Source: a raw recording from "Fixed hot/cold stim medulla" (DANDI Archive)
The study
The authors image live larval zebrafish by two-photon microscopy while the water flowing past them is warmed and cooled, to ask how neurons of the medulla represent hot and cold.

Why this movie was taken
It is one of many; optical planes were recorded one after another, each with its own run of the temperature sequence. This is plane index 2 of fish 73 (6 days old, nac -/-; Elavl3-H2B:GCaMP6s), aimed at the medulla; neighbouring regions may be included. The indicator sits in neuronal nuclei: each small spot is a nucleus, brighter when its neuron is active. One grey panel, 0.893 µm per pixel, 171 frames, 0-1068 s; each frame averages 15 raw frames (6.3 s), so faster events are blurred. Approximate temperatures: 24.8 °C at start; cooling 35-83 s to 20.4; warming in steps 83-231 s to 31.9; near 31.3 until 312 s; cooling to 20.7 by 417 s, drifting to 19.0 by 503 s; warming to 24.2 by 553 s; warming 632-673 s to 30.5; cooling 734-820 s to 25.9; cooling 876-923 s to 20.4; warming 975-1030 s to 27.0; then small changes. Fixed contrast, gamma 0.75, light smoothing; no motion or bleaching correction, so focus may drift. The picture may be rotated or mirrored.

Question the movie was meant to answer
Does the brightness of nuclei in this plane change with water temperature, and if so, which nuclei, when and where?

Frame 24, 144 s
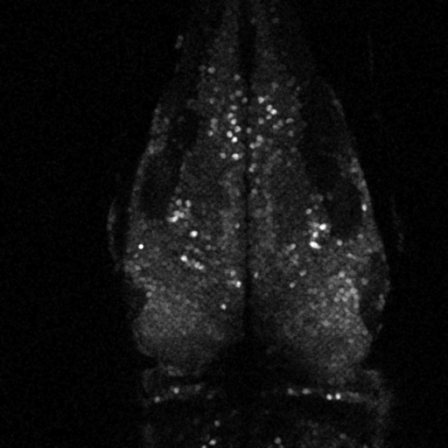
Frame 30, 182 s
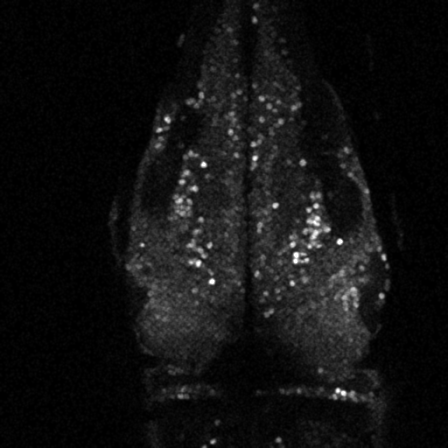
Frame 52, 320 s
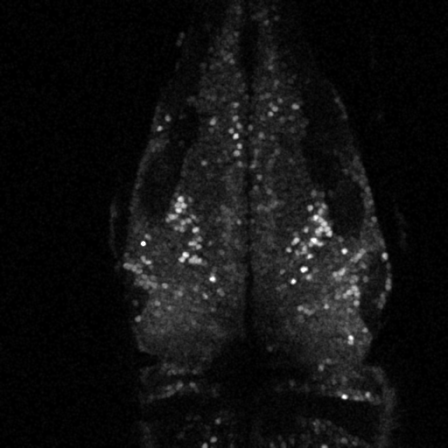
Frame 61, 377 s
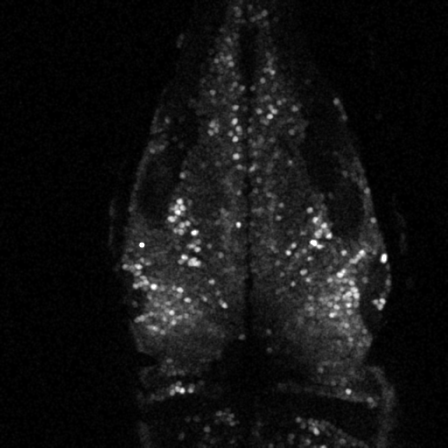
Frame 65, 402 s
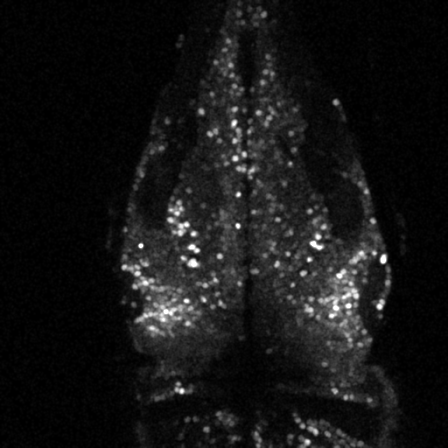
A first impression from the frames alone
Cold-recruited neurons switch off at the start of warming, while the water is still cold. Both groups stay bright through the cold holds (452-484 s, 942-974 s) and are mostly diffuse by 521 s and 986 s. By then the water has probably risen only 1-2 °C above its coldest and is about as cold as when they were firing strongly on the way down (427 s, 911 s). The first cycle (88 to 119 s) fits the same pattern. The same temperature therefore gives opposite states depending on direction. A simple cold thermometer would not do this. It suggests a cold-level drive gated by warming, either through inhibition from warming-sensitive neurons or by rapid loss of an adapted afferent drive. Nuclear GCaMP decays slowly, so the true shut-off may be faster than it looks. Swimming that stops on warming is an alternative.

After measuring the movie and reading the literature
Cold-driven fish neurons quiet early when water warms
In three young zebrafish, most of the hindbrain nerve cells that light up in cold water fade partly during a long cold spell and drop much lower within the first 2-4 °C of logged rewarming, so after a long cold spell the same logged temperature goes with less activity than it did on the way down.

Two clusters at the rostral sides of the hindbrain brighten as water cools. The first reader said they stay bright through cold holds and switch off at the first warming. Three tests that would settle the cause could not be run: a temperature probe at the head, tail tracking, and blocking inhibition.

What is seen: after a long cold hold, 65 of 68 nuclei in this plane were brighter on cooling than on warming at the same logged 21.5 °C, and 59 of 68 after the second hold. The left group, for example, read 0.55 at 20.6 °C going down and 0.24 at 20.9 °C going up. A slow indicator would bend the loop the opposite way, and 6.3 s averaging and display scaling cannot reverse it. Axial drift of single nuclei cannot be fully excluded, but stable nuclei changed only about 6%.

What goes against the description: 52 of 68 nuclei were already fading before warming. In the first cycle, with no hold, the loop was weak here, null in fish 95 and reversed in fish 89.

It repeats after the long hold in 5 of 5 other movies, from three fish in total (72/87, 199/233, 152/164, 60/64 and 48/62 nuclei). After the second hold it is small in fish 95 (0.07). Similar clusters were recognised only in fish 89 and 95.

The best account is a cool response that combines level with an adapting, cooling-sensitive part. The loop grows with time spent cold in most nuclei of all six movies, and adaptation gives a better full fit than level or gate in four of four. It is not proven. Held-out cycles do not always favour it. The fall steepens at warming onset in six of six movies, and in main and fish 89 the nuclei that do not fade in the cold still shut off (18 of 19, 17 of 18); in plane 5 and fish 95 such nuclei show little loop (31 of 58, 7 of 18). Inhibition by warming remains possible for some cells, but I found no warming-on population above chance (10 nuclei against 24 expected), so I withdraw it as evidence.

A thermometer lagging the head by 12-20 s would remove the hold loops. Cycles would need different lags, and tissue shift follows the log closely in this movie, but in fish 95 it leads by 21 s. This stays open.

Cold endings that adapt and fall silent on warming, with hysteresis, are known in mammals (PMC4591370). What is left as new is a central zebrafish case, and no paper on this dataset was located.

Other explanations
1. Warming-triggered inhibition gating a cold-level drive, about 18% as main cause. For: non-adapting nuclei in main and fish 89 still shut off (18/19, 17/18), as do 24/31 in plane 15; modest AIC gain. Against: does not explain the decline before warming; worse full fit than adaptation in 4 of 4 movies; little loop in non-adapting nuclei of plane 5 (31/58), plane 9 (13/21) and fish 95 (7/18). A population of warming-on neurons that could supply the inhibition is NOT established: 10 of 481 nuclei passed my criterion in main, fewer than under circular shifts (mean 24), and the same in all four movies tested. Deciding test, blocking inhibition, cannot be run here.

2. Temperature log lags the head; level-only neurons, about 15% as whole cause. For: a 20 s lead removes the cycle 2 loop in main (33 of 68) and 12 s removes cycle 3; even 6 s reverses cycle 1. Level+shift reaches R2 0.884 with a 24 s lead. Against: half-level crossings imply different leads (about 7, 23, 9 s); tissue shift follows the log at lag 0 in main (R2 0.78) and leads by 9 s in plane 9, but by 21 s in fish 95 and is unusable in fish 89. Warming-on nuclei cannot serve as a clock because they failed the null test. A head probe is needed.

3. Focus drift, bleaching, thermal dimming, about 3%.

4. Swimming that stops on warming, about 4%. No tail record. A crude image-jump measure goes up, not down, at warming in 4 of 4 movies (main 0.13 to 0.27 px), but thermal movement contributes.

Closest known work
- PMC4591370 (opened, passages), nearest: Olivares et al. 2015, model of mouse corneal cold endings with TRPM8. Same: firing rises on cooling, adapts, is silenced on warming; Fig. 7 caption 'Mechanism of hysteresis in the response to cold', attributed to slow desensitisation. Differs: mammalian peripheral endings and spikes. What is left as new: such a loop in central hindbrain nuclei of larval zebrafish (3 fish), growing with time in the cold.
- PMC13171105 (opened, passages): mouse cold-selective lamina I projection neurons; mentions likely adaptation of Trpm8 afferents. No loop in the passages read.
- PMC8374708 (not opened; abstract): lamina I imaging with natural stimuli.
- PMC4843090 (not opened; abstract): cockroach cold receptors excited by cooling, inhibited by warming.
- PMC9831669 (not opened; abstract): spinal inhibitory neurons tuning cold sensitivity; a lead for the inhibition rival.

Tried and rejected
- Level-only with indicator decay: R2 0.72-0.88.
- One fixed sensor lag as whole cause: leads differ by cycle, but 12-20 s would remove the hold loops, so not fully excluded.
- Gate without adaptation: worse full fit in 4 of 4, though close or better on held-out cycles in main and fish 95.
- Output depression models: leave-cycle-out R2 0.50-0.86.
- Warming-on nuclei as inhibitor or clock: withdrawn; 10, 6, 19 and 4 found against null means of 24, 26, 39 and 26.
- Diffuse background as thermometer: too weak in three of four movies; tissue shift usable only in main and plane 9.
- Not testable here: head temperature, tail movement, blocked inhibition, axial focus.

